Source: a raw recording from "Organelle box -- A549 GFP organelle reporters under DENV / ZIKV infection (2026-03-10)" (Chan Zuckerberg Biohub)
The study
Live A549 human lung adenocarcinoma cells, each well carrying one GFP-tagged marker (NPM1, H2BC21, ACTB, SLC3A2 or G3BP1), were imaged in 3D every 6 hours on a spinning-disk confocal, in two uninfected wells and in wells given Dengue or Zika virus. The aim of the collection is to compare organelle markers and label-free cell appearance over time across these conditions.

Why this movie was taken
It is one field of an uninfected control well (A3) with the ACTB marker, one of 31 control fields; 16 Dengue and 15 Zika fields share the marker and display settings. Left: GFP-tagged ACTB (actin cytoskeleton), maximum projection that may not span the whole cell depth, gamma 0.7, brightest parts may saturate. Right: label-free phase reconstructed from brightfield, one plane. Frames are at 0, 6, 12 and 18 h after the first; filming began a few hours after virus was added to the infected wells. Scale 0.353 µm per pixel. Cells can move, divide or detach unseen between frames. Bleaching, drift and focus are uncorrected. Fields of one well may overlap and are not independent replicates. The field was not chosen for what it shows.

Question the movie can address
Without virus, what do cell shape, cell number, position and the actin-marker signal do over 18 h, as a baseline for the infected wells?

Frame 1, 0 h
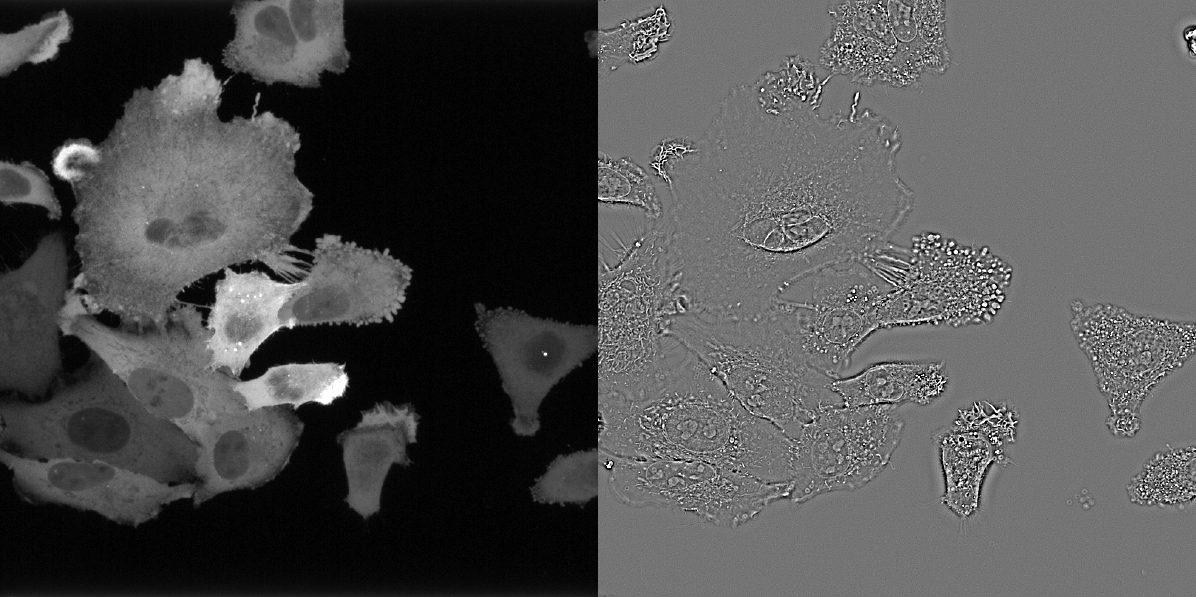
These A549 cells, an epithelial line from a lung adenocarcinoma, carry GFP-tagged β-actin, which reports both the soluble monomer pool and filaments. Cells normally advance by polymerising branched actin at the front, gripping the substrate through adhesions, and contracting the rear with myosin. Without virus, this field tests how much shape, position, number and actin signal vary over 18 h, so that such changes are not later credited to Dengue or Zika. Six-hour gaps will show outcomes rather than individual protrusions.

The culture is now sparse, attached and well spread: a contacting group lies beside open substrate with scattered single cells. Much of the marker is diffuse in the cytoplasm and lower over nuclei, as expected for a large monomer pool. Several cells look polarised, with actin concentrated at one end in a ruffle-like edge, notably the small bright cell at the group's margin and the isolated cell below it. Another cell's free edge carries rounded knobs, probably blebs or short ruffles, while thin strands join it to a very large neighbour, probably retraction fibres or filopodia. That giant cell has a lobed or multiple nucleus, suggesting polyploidy or failed cytokinesis. Brightness differs greatly between cells, probably through tagged-actin expression and cell thickness, so virus-free heterogeneity is already substantial.

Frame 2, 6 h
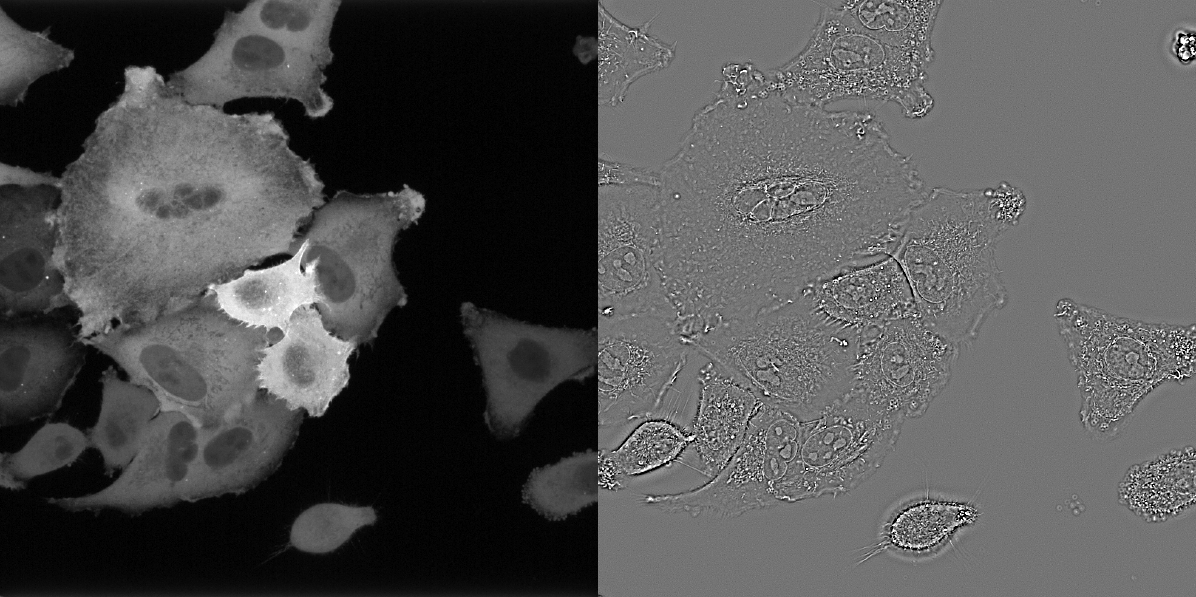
The uninfected cells are remodelling and rearranging: the cells beside the giant press together while the lower part of the group opens gaps. The knob-edged cell has probably become the flat, broad cell now abutting the giant cell: its knobs are gone except for a ruffled corner, and its strands have given way to contact. That suggests transient protrusions replaced by lamellar spreading. The two brightest cells are probably the same pair, and the marginal one has lost its dense actin cap and spread, with short spikes around its edge. It has gained neighbours, which may have quietened the cap, but part of its margin still faces open substrate, so spontaneous turnover is as plausible.

The giant cell stays put, and its nucleus now resolves into several lobes, strengthening the case for a multinucleate or polyploid cell. The isolated cell, if the same one, has shifted about 30 µm and shrunk from roughly 740 to 430 µm², a compact teardrop trailing retraction fibres with no nucleus distinguishable. Withdrawal of adhesion, early mitotic rounding or detachment could all explain this. Lower in the group, the broad dim cell is no longer recognisable; two small, thicker cells joined at a narrow point lie in its place. They are possibly its daughters, but migration cannot be excluded across six hours. Strong shape change therefore needs no virus.

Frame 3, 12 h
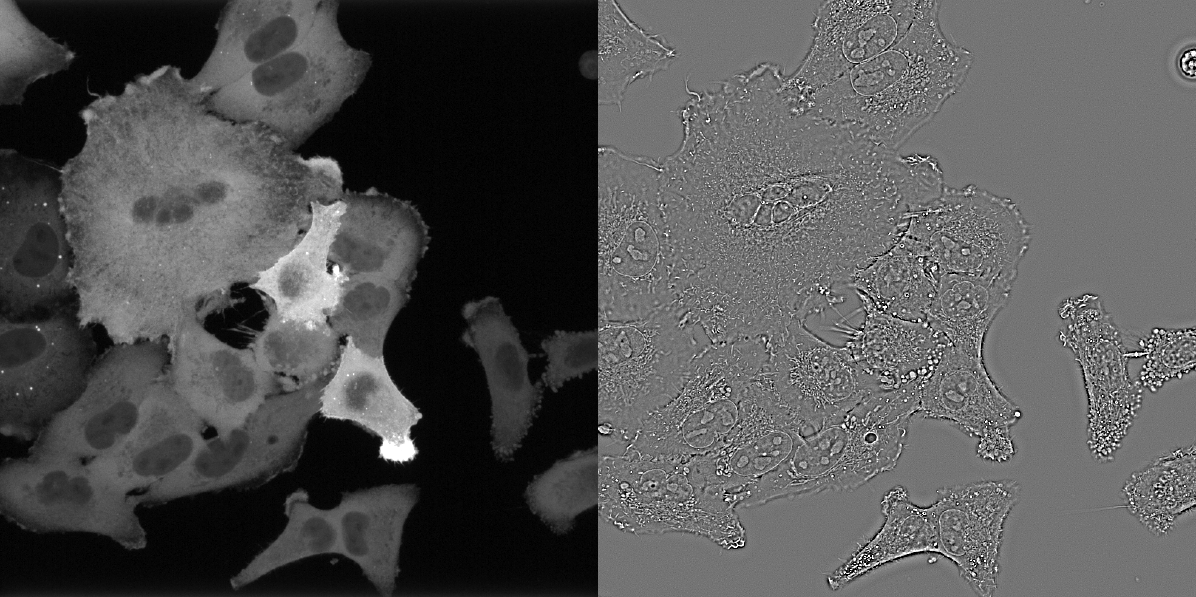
The uninfected cells keep migrating and changing neighbours, and some have probably divided: about 20 nuclei are visible, against about 16 six hours earlier. The clearest case is beside the giant. The single pale cell with one large nucleus (about 290 µm²) is gone, and two cells of matching actin brightness flank a new gap of about 250 µm² crossed by thin strands. One is flat with a smaller nucleus (about 190 µm²); the other is compact, blebbing at its edge and has an indistinct nucleus. Daughters respreading after mitosis would explain this, since daughters respread along retraction fibres into the mother's footprint [PMC7614879], though neighbours simply pulling apart would also leave such strands.

Where the teardrop cell sat, two nuclei now lie in a spread, waisted outline. This favours the earlier mitotic-rounding reading, though a binucleate cell or an arriving neighbour remains possible. The flat cell beside the giant showed one nucleus and its territory now holds two, less clearly a division.

The two bright cells, if the same pair, have parted. One stretches along the giant's border; the other has moved outward about 25 µm and carries a dense, spiky actin cap facing open substrate. Free space may favour the cap, which is reversible. The giant has barely moved. The triangular cell has narrowed into a strip tethered to a blebbing neighbour, again without virus.

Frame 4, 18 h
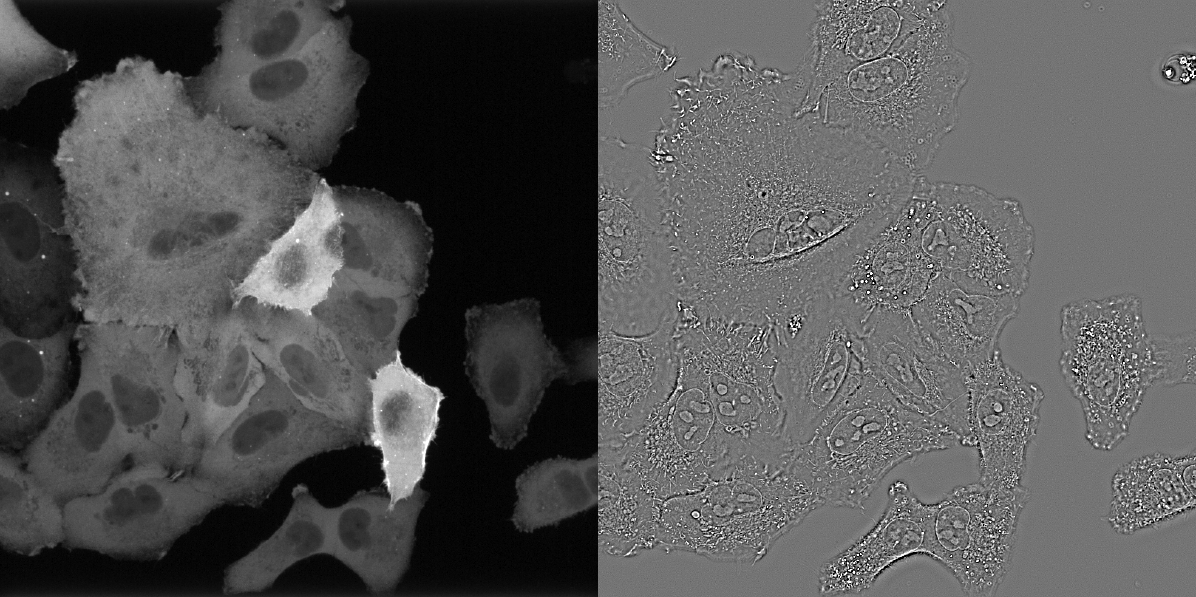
The uninfected cells have re-sealed the group by spreading and sliding over one another. The gap beside the giant cell is filled and its retraction fibres are gone. The two pale cells that flanked it now lie as overlapping wedges with elongated nuclei of similar size (about 165 and 175 µm²), and the one that was blebbing has flattened. That fits completed respreading of two daughters, though their birth was not filmed. Roughly as many nuclei lie in the group as before, so spreading and migration probably closed it without further division. Cells now cover about 61% of the field, against 42% at the start.

The bright marginal cell, if the same one, has dismantled its actin cap and stretched into a taper, with actin along its cortex and its tip meeting the two-nucleus cell. Contact at the tip may have quietened the cap, but about half of its margin still faces open substrate, so spontaneous turnover fits as well. The two-nucleus cell still shows no clear boundary between its nuclei, so binucleation remains as plausible as recent division.

The giant cell's nuclei have shifted about 12 µm toward the group, back to the off-centre position of 0 h, and its opposite edge ruffles as it did then, so this is no clear sign of new polarity. Its actin marker is now more even, having been denser around the nuclei. The strip-like cell has broadened again. The virus-free baseline therefore includes reversible shape changes and opening and closing contacts, without widespread rounding.

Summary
A549 cells move by polymerising actin at protrusive edges, gripping the substrate and contracting their rear; neighbours and free space can influence where protrusions form. ACTB-GFP reports monomer and filaments together, so much of its signal is diffuse.

At 0 h, a spread group and scattered single cells included several with actin-rich, ruffled ends. By 6 h cells beside the giant had pressed together while gaps opened lower down. The small bright cell, if correctly matched, had lost its cap and spread among neighbours, while the isolated cell had probably become a compact teardrop. At 12 h a pale cell had been replaced by two matching cells, one blebbing, on either side of a strand-crossed gap, probably daughters; a bright cell at the free edge carried a new cap, and two nuclei occupied the teardrop's former area. By 18 h the pale pair had spread over the gap and the cap was gone. The giant cell kept its place and its lobed nuclear cluster, whose nuclei ended off-centre as at 0 h.

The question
The movie answers this partly. Shape clearly changes without virus: cells spread, narrow, round partly and respread (all frames). Cells cover about 42, 46, 54 and 61% of the field at 0, 6, 12 and 18 h, and three other control fields rise similarly. Contacts open and close (12 and 18 h), and smaller cells move while the giant stays in place. Actin caps appear and disappear (0, 6, 12 and 18 h), but cell-to-cell brightness differences persist. Mean signal over cells falls by about a tenth as they spread; other control fields rise, hold or fall, so no consistent loss appears.

Visible nuclei rise from about 14 to 16, 20 and 21, counting the giant's cluster as one. Division probably contributes, but migration across the field edge and multinucleation cannot be excluded at six-hour intervals. No widespread rounding or detachment appears. One field cannot define the well's baseline or show a viral effect; other control and infected fields are needed.

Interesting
1. The giant cell, about 5,000 to 5,700 µm², keeps a multilobed nuclear cluster throughout, and a smaller cell low in the group also has a lobed nucleus at 12 and 18 h. Polyploidy or failed cytokinesis could explain this. Abnormal nuclear form is fairly certain; its origin is not. DNA content measurement, membrane staining and minute-scale imaging would test it.

2. The bright marginal cell's dense cap is present at 0 h, absent at 6 h, present at 12 h facing open space, and absent at 18 h when its tip meets another cell. Contact can collapse protrusions through Rho GTPases [PMC2927909], but about a quarter of its margin was free at 6 h and half at 18 h, so spontaneous turnover is at least as likely. Confidence is low, given uncertain identity. Frequent imaging with a Rac sensor on micropatterned contacts would separate these.

3. Two probable divisions differ in outcome. The pale pair is separated by a gap at 12 h and overlaps at 18 h, whereas the two-nucleus cell beneath the group shows no clear internal boundary at either time and could be binucleate or two closely joined daughters. Confidence is moderate for the first and low for the second. A membrane marker, midbody staining and continuous lineage tracking would decide.

